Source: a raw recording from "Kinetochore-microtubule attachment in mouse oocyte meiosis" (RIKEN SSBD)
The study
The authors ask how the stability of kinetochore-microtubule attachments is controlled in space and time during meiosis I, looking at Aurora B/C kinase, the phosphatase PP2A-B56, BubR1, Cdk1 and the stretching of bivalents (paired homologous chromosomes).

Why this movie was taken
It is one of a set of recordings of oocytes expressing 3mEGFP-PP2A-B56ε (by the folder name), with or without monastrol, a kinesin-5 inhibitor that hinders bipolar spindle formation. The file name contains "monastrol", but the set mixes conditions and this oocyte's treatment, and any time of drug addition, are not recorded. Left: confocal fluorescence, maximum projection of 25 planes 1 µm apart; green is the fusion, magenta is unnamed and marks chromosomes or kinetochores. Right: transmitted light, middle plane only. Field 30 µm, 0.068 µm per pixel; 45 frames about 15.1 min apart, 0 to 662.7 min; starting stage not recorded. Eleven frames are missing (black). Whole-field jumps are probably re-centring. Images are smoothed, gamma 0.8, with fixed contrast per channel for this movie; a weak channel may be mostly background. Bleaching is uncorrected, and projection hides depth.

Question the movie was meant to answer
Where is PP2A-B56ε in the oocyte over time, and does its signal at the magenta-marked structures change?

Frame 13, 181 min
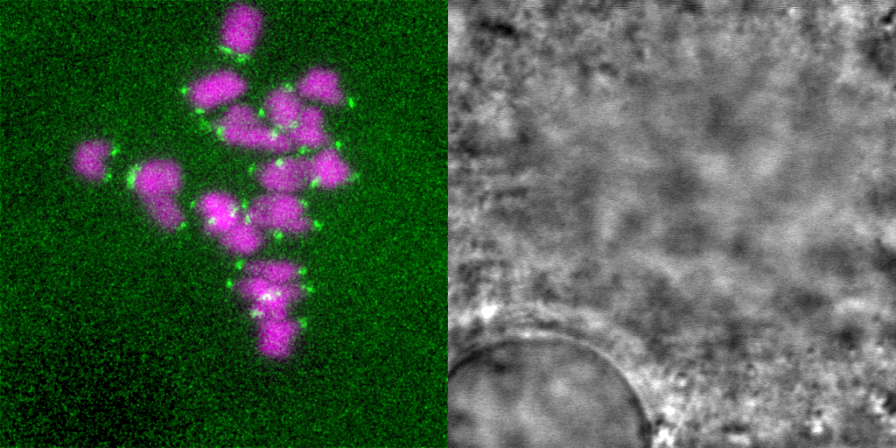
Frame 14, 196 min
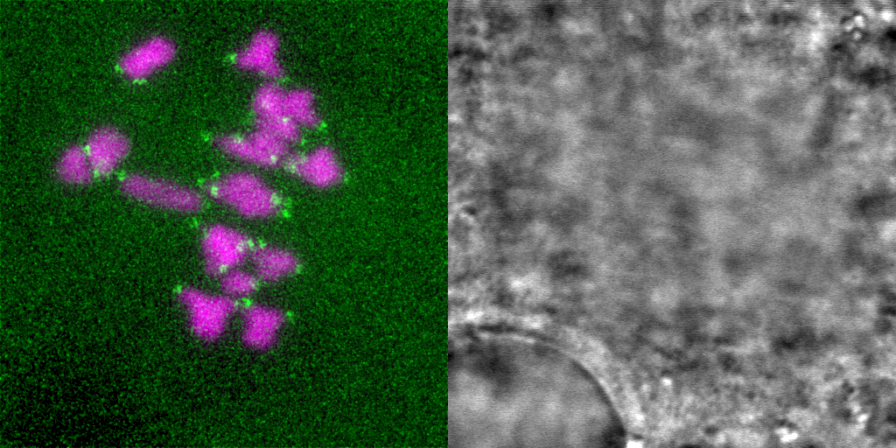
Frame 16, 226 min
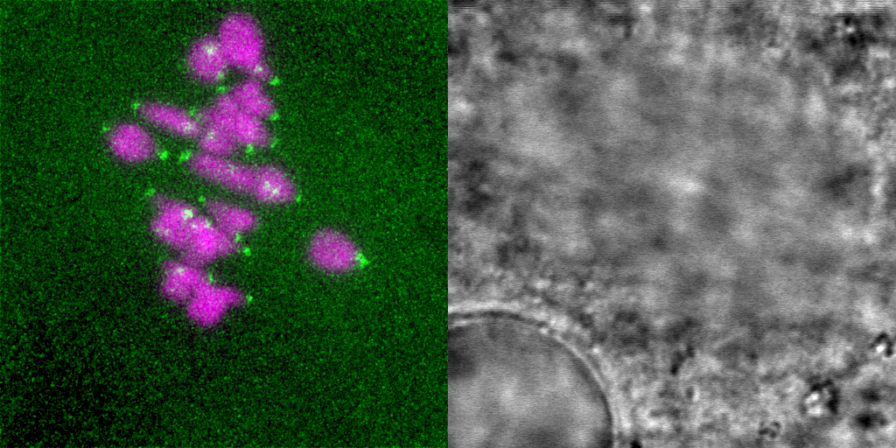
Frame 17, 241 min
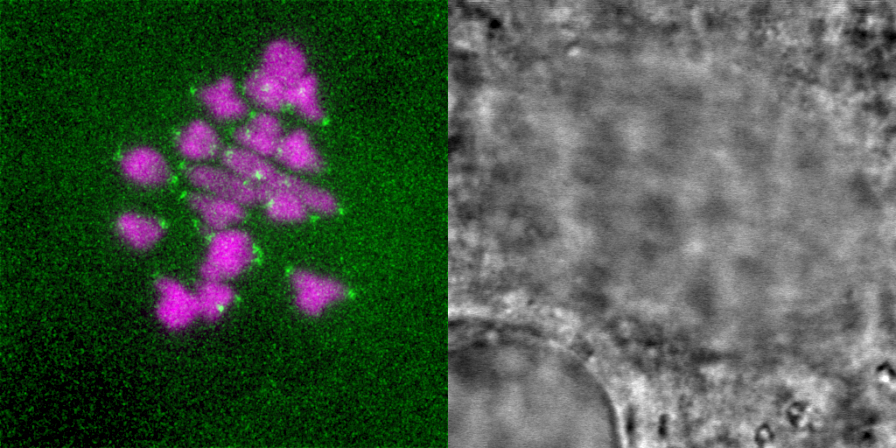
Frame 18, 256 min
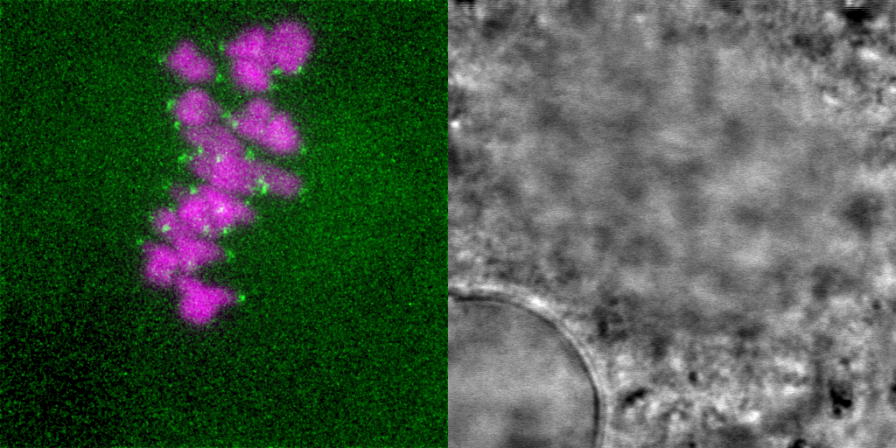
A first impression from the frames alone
PP2A-B56ε falls in two steps: a slow halving before and during plate formation, a plateau, then a sharp drop at probable anaphase. Seen: the brightest clusters hold to 181 min, fade to about half their height above cytoplasm by 286 min, level off to 361 min, then nearly vanish at 377 min. Diffuse fusion changes much less and chromatin edges stay crisp. Inference: there may be two pools, one that declines as attachments form and one that leaves only when the anaphase programme starts. A simple model in which phosphatase accumulates to stabilise attachments predicts a rise, not this fall. Companion oocytes differ (one lost clusters, two gained), so oocyte state or treatment may set the direction.

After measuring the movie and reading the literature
Kinetochore signal falls in two oocytes, rises in two
In 2 of 4 mouse egg cells filed under the same fluorescent phosphatase, the signal on chromosome attachment sites starts bright and fades well before the chromosomes separate; in the other 2 it rises from nothing, and the recordings cannot tell whether the pairs differ in biology, treatment or the protein they carry.

What cannot be tested comes first. The pixels do not show which construct or drug each oocyte received, there is no constant kinetochore marker, and attachment was not measured. The cause of the falling signal is therefore inference.

Before a mouse egg divides, spindle fibres must hold its chromosomes firmly. The source abstract says PP2A-B56 is progressively recruited to kinetochores and stabilises attachments. Of four oocytes filed under PP2A-B56ε, two follow that course (L9, L17) and two do the opposite (this movie and L5).

Here spot height is steady from 75 to 181 min, then falls to 41% by 286 min; integrated signal falls to 35%. Chromatin is steady, cytoplasm varies by about 10%, and clipping hides part of the early signal, so bleaching, focus or sideways separation of clusters do not explain most of it. Between 361 and 377 min, as chromosomes separate, about three quarters of the remainder goes; a 25% dimming of chromatin explains a minor part. Whether a true plateau lies between is unclear: a simple decay fits the 181-361 min heights as well. L5 repeats the early fall, but its late fall is partly optical.

The two-pool idea is possible but not needed. One decaying pool plus removal at anaphase fits similarly. Both falling oocytes regain weak spots early in meiosis II and lose them, in this movie without further separation, so loss does not always need anaphase. Loss after separation occurred in all three dividing oocytes, including L9, which still had about three quarters of its signal in early separation. Brightness did not track distance from the plate.

The pairs also differ in where the brightest spots sit at mid-stage (59% and 59% beyond the chromatin edge against 15% and 29%). This is inconsistent later and depends on contrast and projection. The diffuse signal separates this movie from L9 only in the first two usable frames after nuclear breakdown. Monastrol does not sort the pairs: L9 divides and L17 looks monopolar, yet both rise.

I think a different reporter, co-injection or treatment most likely (about 50%), because opposite courses with different positions are more than expected of one reporter. Mad2 leaves mouse oocyte kinetochores on a similar schedule (PMC7363986). Genuine B56ε shed on attachment (about 30%) is predicted from mitosis (PMC7072534). With four oocytes neither is established.

The paper could not be opened. The deciding check is the injection and treatment map of the 130420 session, then counting rising and falling oocytes across all positions.

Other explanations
Real PP2A-B56ε, shed as attachments form, with oocyte state deciding the direction (about 30%). For: all file names; in mitosis PP2A-B56 is recruited by BubR1 on phosphorylated Knl1 and removed as PP1 silences it (PMC7072534). Against: L9, also bipolar and dividing, gains signal through alignment (1 oocyte); spot brightness did not follow distance from the plate.
Two pools, the first reader's idea (about 10%). For: two falls at different rates. Against: a single pool decaying, then removed at anaphase, fits about as well; signal also disappears in meiosis II without anaphase.
Monastrol sets the direction (about 5%). Main, L5 and L9 all divide; only L17 looks monopolar, yet L9 and L17 both rise. Washout or partial effect not excluded.
Optics or display (about 5% for main's first fall). Maximum projection can merge stacked kinetochores and raises the noise floor, smoothing lowers peaks, and saturation clips early values; but saturation works against the fall, the floor is subtracted, the integrated signal falls, chromatin is steady and the signal later returns. Projection of turning bivalents may shape the position result. In L5 the later fall is partly optical: cytoplasm falls 64 to 35 while spots fall 76 to 18. The size of the 377-min drop is partly optical too.

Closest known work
Nearest: PMC7072534 (opened), review of PP2A-B56 in mouse oocyte meiosis I. Same protein, cell and stage. It reports accumulation into metaphase I, as in L9 and L17, and describes removal of PP2A-B56 on attachment in mitosis. Left as new, if the label is right: a fall before anaphase in 2 of 4 oocytes.
PMC7363986 (opened): citing Wassmann 2003, Mad2 is on mouse oocyte kinetochores 2-4 h after nuclear breakdown and gone by 6 h. Same direction, similar timing; different protein.
PMC4169584 (opened): in mitosis checkpoint proteins accumulate in early prometaphase and are displaced on attachment. Same behaviour; HeLa, not this protein.
PMC6398977 (opened): in nocodazole-arrested HeLa, B56ε is mainly centromeric and proposed to bind Sgo2. Differs: spots here are often at or beyond the chromatin edge.
PMC6018199 (opened): review; Mps1 and Aurora B help raise kinetochore PP2A-B56. Mitosis only.
PMC2082075 (opened): Mad2 dosage and timing in mouse oocytes; no kinetochore trace in the passages read.

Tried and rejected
Sideways cluster resolution or bleaching as main cause of the first fall: rejected by integrated signal and steady chromatin.
Brighter off-plate spots: striking at 226 min, but not general. Of 11 frames in main one was positive at p<0.05 (frame 17); L9 one of 8 positive (frame 21); L5 two of 7 negative (frames 19, 23); uncorrected for multiple tests. Distance is a poor proxy for attachment.
Variance-against-mean calibration between movies: unusable, large intercepts.
First diffuse-ratio measure mixed vacuole and polar-body edges; replaced by a check, which weakened the contrast.
Corrections to my first draft: the plateau was overstated, because AICc on 181-361 min does not require one; the position and diffuse differences hold only at some stages; the meiosis II signal reaches background by 602 min, not 618.

